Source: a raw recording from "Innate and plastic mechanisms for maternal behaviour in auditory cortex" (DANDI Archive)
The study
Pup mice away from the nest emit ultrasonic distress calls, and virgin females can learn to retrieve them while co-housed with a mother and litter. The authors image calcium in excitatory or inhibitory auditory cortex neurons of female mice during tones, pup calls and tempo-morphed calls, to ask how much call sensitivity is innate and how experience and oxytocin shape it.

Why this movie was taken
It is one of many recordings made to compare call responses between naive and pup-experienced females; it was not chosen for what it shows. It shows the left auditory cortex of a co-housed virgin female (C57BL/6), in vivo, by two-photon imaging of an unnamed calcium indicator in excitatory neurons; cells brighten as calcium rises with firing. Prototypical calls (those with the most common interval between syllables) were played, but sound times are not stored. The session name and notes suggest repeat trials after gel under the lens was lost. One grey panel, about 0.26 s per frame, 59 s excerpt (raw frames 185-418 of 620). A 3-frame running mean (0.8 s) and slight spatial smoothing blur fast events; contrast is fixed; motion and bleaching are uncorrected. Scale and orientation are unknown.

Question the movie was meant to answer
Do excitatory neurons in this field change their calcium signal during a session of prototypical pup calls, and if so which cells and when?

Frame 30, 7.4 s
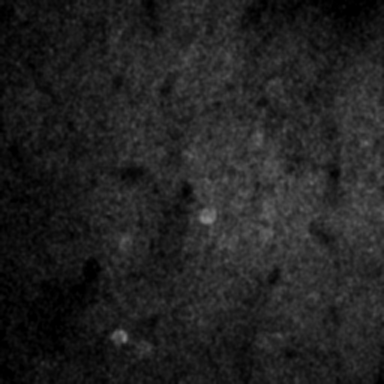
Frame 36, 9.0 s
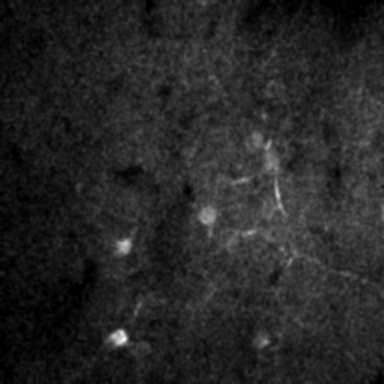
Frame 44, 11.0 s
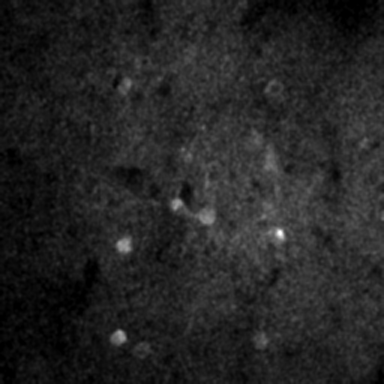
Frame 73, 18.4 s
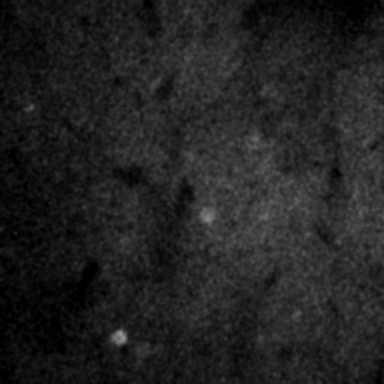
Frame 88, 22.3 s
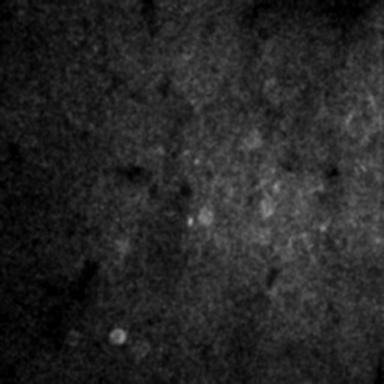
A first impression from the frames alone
Fine processes follow a 10.2 s rhythm that the bursting somata do not. Small spots and neuropil beyond the gap brighten near 4.9, 15.1, 25.3, 35.6, 45.8 and 56.1 s. Other recordings in the dataset brighten at the same point of a 40-frame cycle. The strong somatic bursts do not keep this rhythm, here or in two other recordings of the field (see notes). If the cycle marks the calls, these neurons may receive call-timed input that rarely reaches spike threshold at the imaged somata, or the processes may be axons from cells elsewhere. Sound as the cause is inferred, because sound times are missing.

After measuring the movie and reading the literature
Trial-timed glow in neuropil, not bursting cells
In one part of this mouse's auditory cortex the background tissue and a few tiny spots brighten about one second into each 10-second trial, probably because a sound was played, in the same places in three recordings, while the five brightest bursting cell bodies do not keep that timing.

What cannot be tested comes first: sound times are missing and there are no silent trials, so sound as the cause is inferred.

The reader saw fine processes brighten every 10.2 s while bursting cell bodies did not. The neuropil part holds. In the upper left of the field, neuropil rises in 6 of 6 cycles at the predicted frames, while the right side is flat. The whole field does not show the rhythm. The patch was picked on this clip, so I tested it on the two other recordings of the field alone: it repeats (p=0.0019, or 0.0025 with motion removed).

The process part must be narrowed. A few puncta lock well; two rise in 16 of 17 trials. Found in this clip without using phase and tested only on the other two recordings, 8 of 33 small upper-left objects lock at p<0.01, against 3 of 61 elsewhere. But most do not: only 35 of 112 large events in those 33 objects fall on the cycle (31%, chance 15%), and this clip alone does not separate them from chance convincingly (4 of 33). Two conspicuous spots fire in just one of six cycles here.

The five brightest bursters ignore the cycle in 15 of 15 tests. With five or six trials per recording, that is weak evidence for sparse cells, and two other somata lean toward the cycle in later recordings. In mouse 1148, active pixels lock as strongly as neuropil; mice 606 and 487 show no clear locking.

The cycle has a natural source. Recordings last 20 + 40n frames, and three named calls at five trials each give exactly 620. The 40-frame period is therefore almost surely the trial. In-plane movement does not explain the result, but image similarity drops slightly at this phase in the other two recordings and a vessel-contrast measure shifts in one, so axial movement is not excluded. Nor is the response always local: it covers most of the field in 585. Averaging and smoothing cannot create a 40-frame cycle.

Cause: a sound-evoked response is likely (0.85). 'Input that rarely reaches spike threshold' is untested. Paired, all-or-none flashes (r=0.92 and 0.87, but 0.23 in the third recording) suit dendrites of spiking cells outside the plane better; axons remain possible.

The nearest paper opened, PMC5519560, already reports neuropil more reliable than somata in visual cortex. What remains is a replicated auditory example in one mouse, and a recovered trial clock. The source paper itself could not be opened.

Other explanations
(a) Trial-locked tissue movement, 0.07. For: image similarity to the mean is lower at phases 3-6 in 585 (0.888 v 0.905) and 586 (0.892 v 0.913); vessel-to-surround contrast falls most at this phase in 585 (-1.47 SD, lowest of 40), though brighter neuropil around a dark vessel gives that too; main-clip neuropil correlates with vertical shift (r=0.49). Against: main clip shows neither (0.893 v 0.893; vessel -0.14 SD, rank 26) and 586 vessel 0.39 SD; frame-to-frame motion ranks 38, 40, 17 of 40; result is unchanged with or without motion regression. Axial motion not excluded.
(b) Chance or picked region, 0.02. Held-out p=0.0019-0.0025; few trials (17 over three recordings).
(c) Equipment artefact at trial start, 0.02: would be field-wide; main-clip right side is flat.
(d) Non-auditory cue or arousal at trial start, 0.05: needs silent trials, cannot be run.
(e) Spots are axons, cortical or thalamic, 0.25: label missing.
(f) Bright somata are masked by slow, sparse bursts: 5-6 trials per recording give low power for them. Open.

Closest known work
Nearest: PMC5519560 (opened, passages): in mouse V1 L2/3, neuropil responds to gratings more reliably than adjacent somata and may carry input from other areas. Same: neuropil locks to the stimulus better than somata. Left as new: auditory cortex, pup-call session, same puncta over three recordings; timing only inferred.
PMC5614559 (opened, passages): thalamic boutons in mouse auditory cortex are tone-responsive, locally mixed. Differs: selective axon label, tones.
PMC9233502 (opened, passages): about 20% of L2/3 tuft dendrites in auditory cortex of anaesthetised mice respond to tones. Differs: fear conditioning, known tones.
PMC8387235 (opened, passages): left auditory cortex photometry and units to pup calls rise with co-housing. Differs: no process-level imaging.
PMC11538960 (abstract only): L2/3 neurons respond to ultrasonic calls; somata.

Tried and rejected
Field-mean periodicity: none. Whole-field neuropil: rank 7 of 40 in the main clip; 1, 3 in 585, 586; 1 in 1148; 18 and 20 in 606 and 487. Trial-map correlation: rank 2, 2, 4 in EV42; 19, 14, 17 in 606, 1148, 487. Patch search in other mice: 606 best 7 of 40, 487 best 3 in 9 patches, neither convincing. All 32 peaks on-cycle in five spots came from spots chosen for locking; the unchosen set gives 35 of 112, which replaces it. Objects counted with all three recordings and 0.8 neuropil subtraction: 8 of 40 v 2 of 77; with full subtraction 7 of 40 v 2 of 77. Oblique process in 585 as parent of the paired spots: lights later, r=-0.07 to 0.29. Call identity: order unknown, not tested.
PROCESSING: the 3-frame mean and 0.9 px smoothing blur timing by about one frame but cannot make a 40-frame cycle; contrast is fixed, so display scaling cannot either; percent changes depend on the display offset in a dim corner, so I rely on SD units. The excerpt holds only six cycles.

